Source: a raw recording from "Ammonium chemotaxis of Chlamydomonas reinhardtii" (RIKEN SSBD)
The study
The swimming green alga lies in ammonium-free liquid about 2 mm deep (published protocol: 10^6 cells/ml, even white light) between two 20 mm agarose blocks, one with 21 mM NH4Cl and one with none, so a gradient forms by diffusion. The collection photographs wild-type strains, motility, phototaxis and ammonium-transport mutants, and AGG1 transgenic lines over about 24 h.

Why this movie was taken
It is one of three similar recordings of CC-124 (agg1-) lines expressing AGG1-3xHA. Four 100 mm dishes are seen from above: line #6 in the top row, #13 in the bottom row (inferred from tag positions, uncertain). Blocks are at left and right of every dish; which holds ammonium is not marked, and any difference between columns is unrecorded. Green is the algae's own pigment and reflects local cell density, through movement or growth; single cells are not resolved. Frames 1, 2, 3, 5 and 9 are photos at 0.0, 2.3, 5.9, 12.0 and 25.2 h from setup; the others are black (no photo). About 240 µm/pixel (estimated). Dishes were cropped, centred, rescaled and tiled; small shifts remain, and exposure, tint and glare vary.

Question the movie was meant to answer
Does the distribution of cells in each dish change relative to the two blocks over about a day, and does it differ between dishes?

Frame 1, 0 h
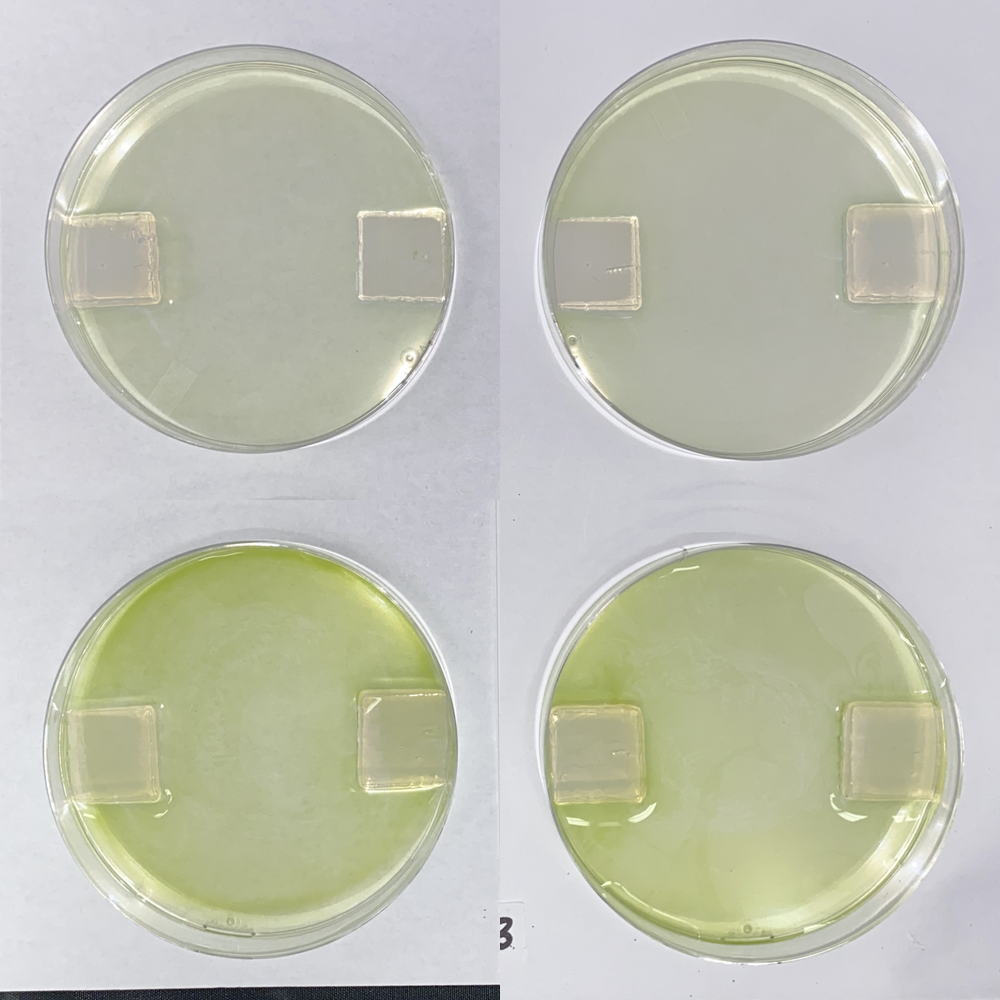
Each dish holds a thin layer of swimming *Chlamydomonas*, single cells that pull themselves along with two beating flagella and can bias their path by light or by chemicals. Ammonium is a preferred nitrogen source for this alga, so moving up an ammonium gradient would bring cells to food. One agarose block should release ammonium while the other serves as the blank. Because small ions take roughly a day to diffuse a couple of centimetres in still liquid, the gradient should be steepest near its source and spread slowly. The cells descend from CC-124, whose agg1- background is known from other work to alter phototactic direction; the test is whether restored AGG1 (tagged with HA) accompanies gathering at one block.

At setup, the presumed line #6 cells are spread almost evenly, their chlorophyll giving a faint, uniform tint with no enrichment at either block. The presumed line #13 cells look denser and are already uneven: they crowd along the walls and thin toward the centre in one dish, and form streaks and a patch beside the left block in the other. Ammonium has hardly had time to spread, so pouring, swirling or a light response more probably made this pattern. It is the baseline for judging later movement.

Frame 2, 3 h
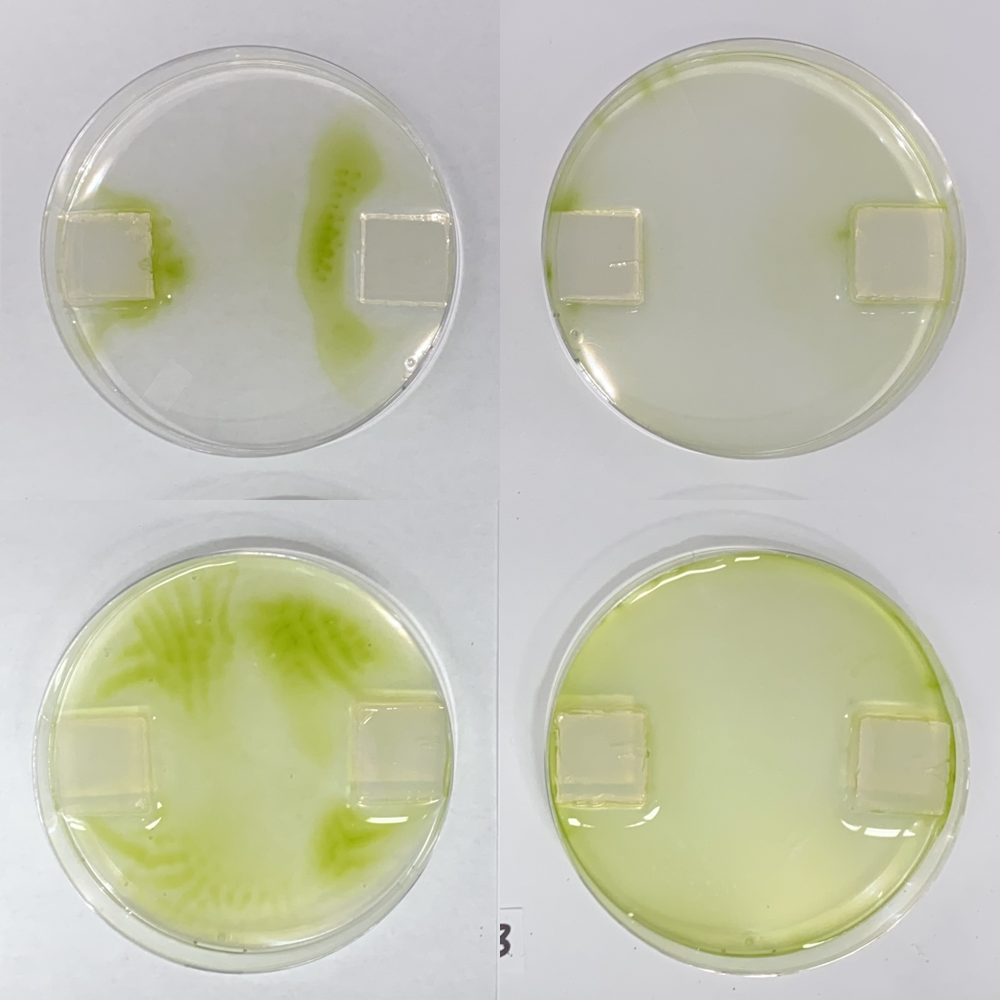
Within about 2.3 h, too short for much growth, the left-column cells have swum into dense groups. In the presumed line #6 dish they have left most of the liquid. Some hug the left block, and the rest form a crescent that curves around the right block but stays about 5 mm from its inner face. Small ions typically diffuse about 6 mm in this time, so the crescent probably follows a contour of something leaving the right block, with cells either repelled close in or collecting at a preferred level. Which block holds ammonium remains open.

In the presumed #13 dish, the wall crowd has broken into four patches that flank the blocks and leave their inner faces clear. The densest patch lies on the right-block side, and the other patch there reaches that block's edge. Their stripes, like the crescent's dots about 3 mm apart, suggest bioconvection: upward-swimming cells pack near the surface, then sink in plumes.

The right-column cells of both lines gather far less, with small patches at the blocks and wall in one dish and a rim along the wall in the other, whose streaks have gone. So the contrast follows column more than presumed line.

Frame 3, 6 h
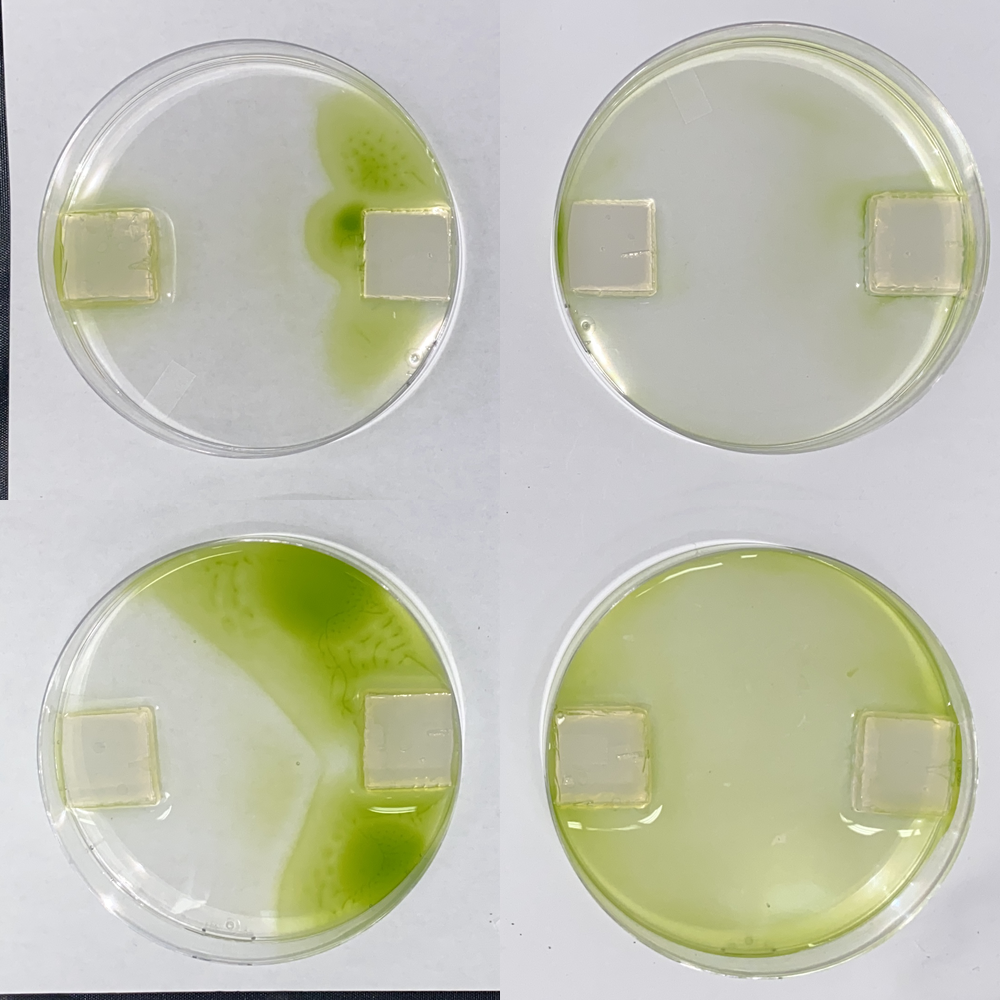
Between 2.3 and 5.9 h, the left-column cells of both presumed lines shift toward the right block. In the presumed #6 dish, the group at the left block has largely dispersed. The crescent has split into three lobes, the middle one touching the right block with a dense knot at its corner. Lasting repulsion near that block is now less likely, though one that fades as the source dilutes still fits. In the #13 dish, the left half has largely emptied and dense masses flank the right block behind a sharp front, leaving a pale gap at its inner face. Dots and wavy lines suggest bioconvection continues.

Directed swimming easily covers these distances. The typical diffusive spread of ammonium is only about 9 mm by now, but a 21 mM source should also send micromolar traces 2 to 3 cm. Convective mixing may extend the signal, or light from one side may steer the cells. In lanes where ammonium spreads by diffusion, wild-type cells reach their steepest accumulation around 6 h (PMC11621555), so an attractant from the right block is plausible, not proven.

The right-column cells still gather far less. The #6 cells thin out between the blocks, with faint enrichment around the right block and a patch along the wall behind the left one. The #13 cells stay diffuse with a rim along the wall, so column still outweighs presumed line.

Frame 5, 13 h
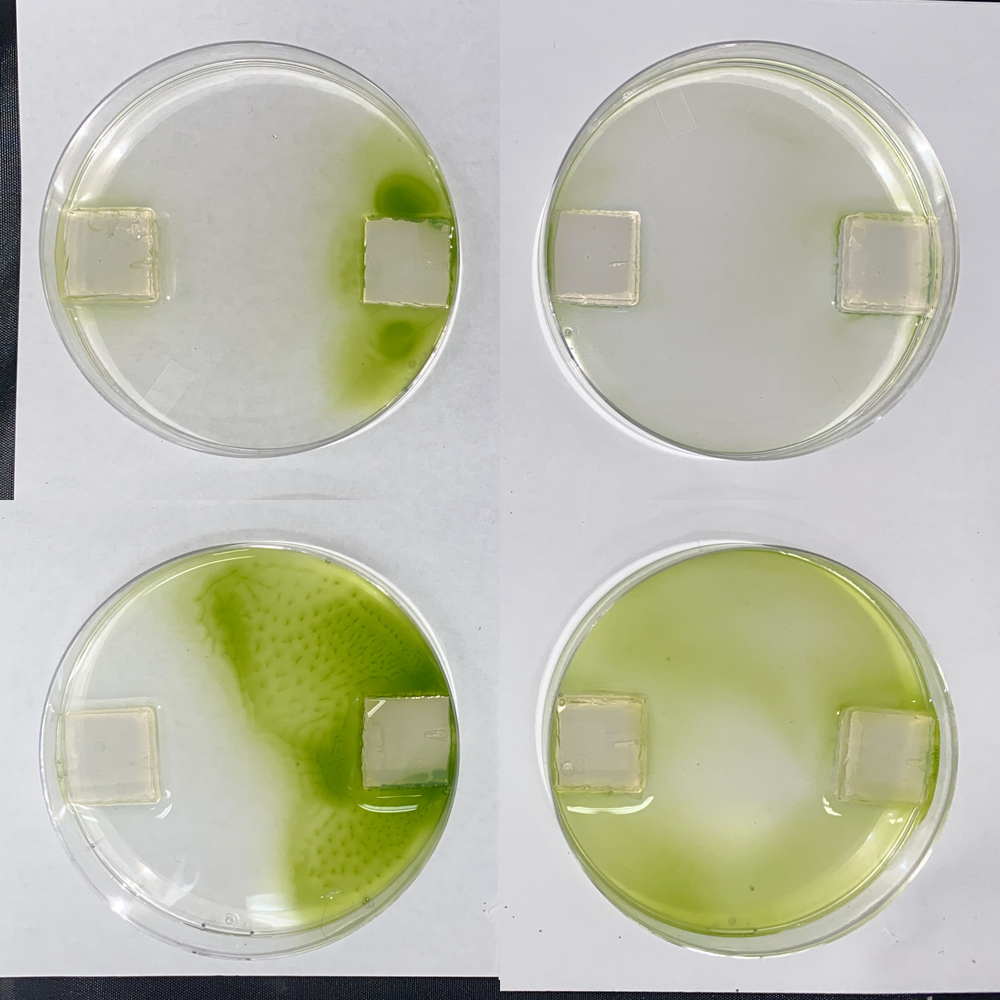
By about 12 h cells of both presumed lines in the left column have reached the right block itself, but only the presumed #6 group has contracted. Its lobes have become two dense knots flanking the block, a thinner band lines the inner face, and the left block keeps only a trace. In the presumed #13 dish the pale gap has filled and cells pack against the block, while the part of the crowd's front opposite that block has moved 15 to 20 mm back toward the dish centre, with a dense band along part of it. Lasting repulsion is now unlikely. An attractant from this block, probably ammonium, fits better; its typical diffusive spread would be about 13 mm by now, and a widening zone or crowding could push the #13 front outward. Side lighting remains possible.

Plume-like dots about 3 mm apart now fill most of the #13 crowd, suggesting that cells still swim upward and sink together, stirring the liquid and perhaps extending the gradient.

The right-column cells still gather weakly. The #13 cells have left a pale area between the blocks for the dish's sides, but they also pack into the narrow gap between the right block and the wall, more than behind the left block, a small bias partly hidden by the block. The #6 cells stay sparse. Growth may add pigment, but cannot empty these regions.

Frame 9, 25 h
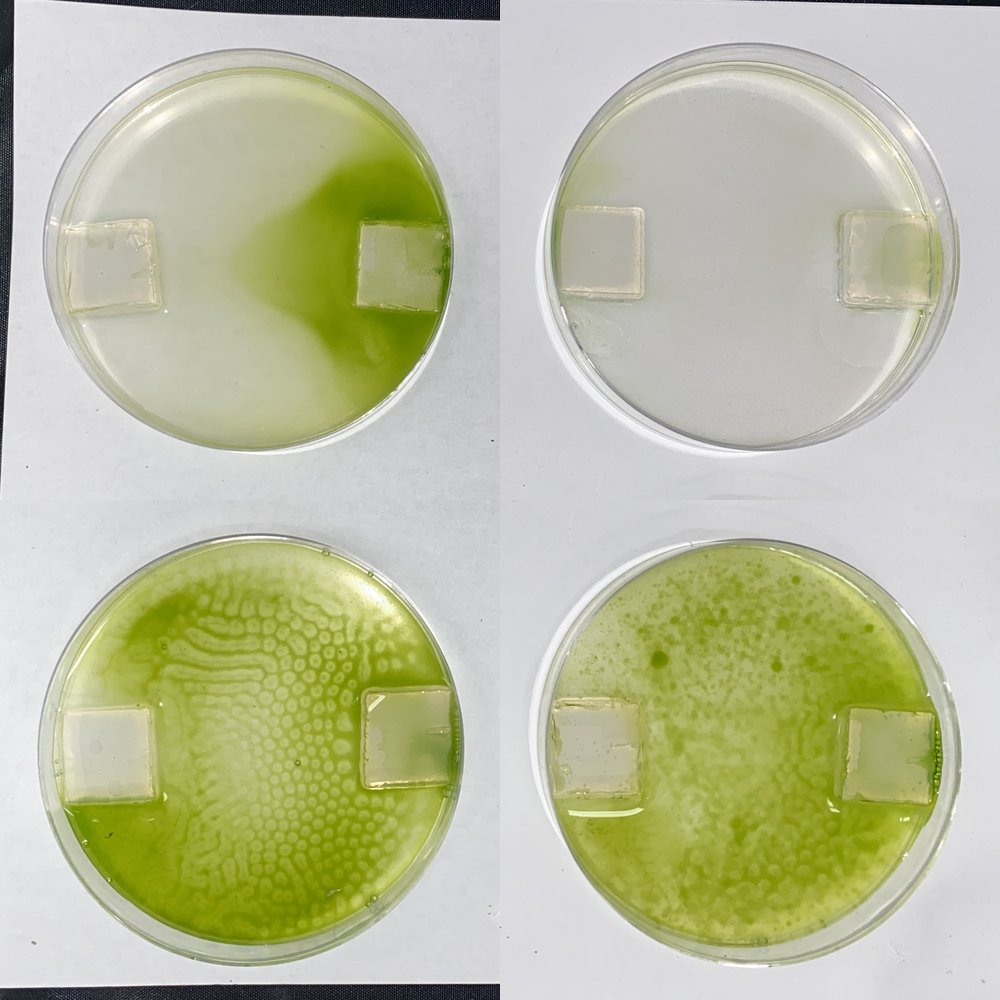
Between 12 and 25 h the presumed #13 cells in the left column give up their gathering, swimming or being carried back across the dish, with dense areas now flanking the left block too. Attraction to the right block has therefore weakened or been overridden, perhaps because dense cells consumed the ammonium or convection mixed the gradient away; changed light could also do this. Their dots have become stripes and a honeycomb with units 3 to 4 mm apart, some pale compartments with dark centres, suggesting bioconvection reorganised across the layer.

The #6 cells in that column still hold the right block but now spread away from it: their two knots have merged into one mass whose central lobe reaches about 3 cm into the dish, up from about 1 cm. Its wider and stronger tint probably includes growth, and the outward spread may follow a widening or fading gradient.

In the right column, #13 cells refill the pale centre with irregular clumps, either plumes or aggregates, denser on the right-block side, and form a dark line behind that block. The #6 liquid is nearly clear; tint at the right block suggests some cells lie beneath or behind it. Final patterns thus differ within columns as well as between them, so column alone no longer explains the contrast, and an AGG1 effect remains unresolved.

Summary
*Chlamydomonas* swims with two flagella and can bias its path by chemical or light cues. Here the cells redistributed faster than growth could explain. At 0 h the presumed #6 cells were nearly even; the denser #13 cells were already uneven. By 2.3 h left-column #6 cells had gathered at the left block and in a crescent about 5 mm off the right one, while #13 cells formed four striped patches flanking the blocks. By 5.9 h both populations had shifted toward the right block, and by 12 h both touched it, consistent with an attractant, probably ammonium; #6 cells had contracted there, while the #13 crowd also spread back toward the centre. Dots in the crowds suggest bioconvection, in which upward-swimming cells sink together and stir the liquid. By 25.2 h the #13 cells had spread across the dish in a honeycomb, perhaps because the gradient was consumed or mixed away; the #6 cells kept the right block but extended about 3 cm from it. Right-column cells never gathered as strongly: #6 liquid ended nearly clear, and #13 cells left the centre by 12 h, then refilled it in clumps, with a growing dense line behind the right block.

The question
Partly answered. Cell distribution changes relative to the blocks, most clearly in the left column: the 2.3, 5.9 and 12 h photos show both presumed lines moving to the right block, and the 25.2 h photo shows #13 dispersing while #6 stays. Dishes clearly differ. Up to 12 h the contrast follows column more than line; at 25.2 h it also differs within columns. Sister recordings from two other days repeat the left-column gathering at the right block in both presumed lines, and there too the left-column #13 cells spread back more than #6 by about 24 h. Right-column cells gathered weakly on one of those days, but clearly at the right block by 12 h on the other, so the column contrast is not fixed. Ammonium from the right blocks is the simplest shared cause; phototaxis-defective strains still perform ammonium chemotaxis (PMC11621555). The movie cannot prove it or show an AGG1 effect, because the ammonium block, the column difference and light direction are unrecorded, starting densities look unequal, line identities are inferred, and no parental control is identifiable.

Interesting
1. Left-column cells first stand off from the right block (crescent at 2.3 h, pale gap at 5.9 h), then reach it by 12 h. A stand-off recurs at 2.9 h in one sister recording, whereas in the other the cells already touch the block. They may prefer an intermediate concentration or avoid a strong early source. Moderately sure of the pattern, unsure of the cause. Test: vary NH4Cl, with equal-salt controls, and map ammonium.

2. In the left-column #13 dish, dense dots at 12 h become pale compartments 3 to 4 mm apart with denser borders at 25.2 h, as gathering is lost. Crowded cells may stir or consume their own gradient. Bioconvection is likely; the link to dispersal is a guess. Test: vary cell density and liquid depth, film from the side and sample ammonium.

3. By 12 h pigment collects between the right block and the wall in three dishes, all but right-column #6, and by 25.2 h it tints all four right blocks more than the left ones, even in the weakly gathering right column. The same bias appears in the sister recordings. Some cells may lie beneath or behind the block, a hidden response. Moderately sure of the bias, unsure of the cause, as glare varies and cells may simply be trapped. Test: lift the blocks, count cells and swap block positions.

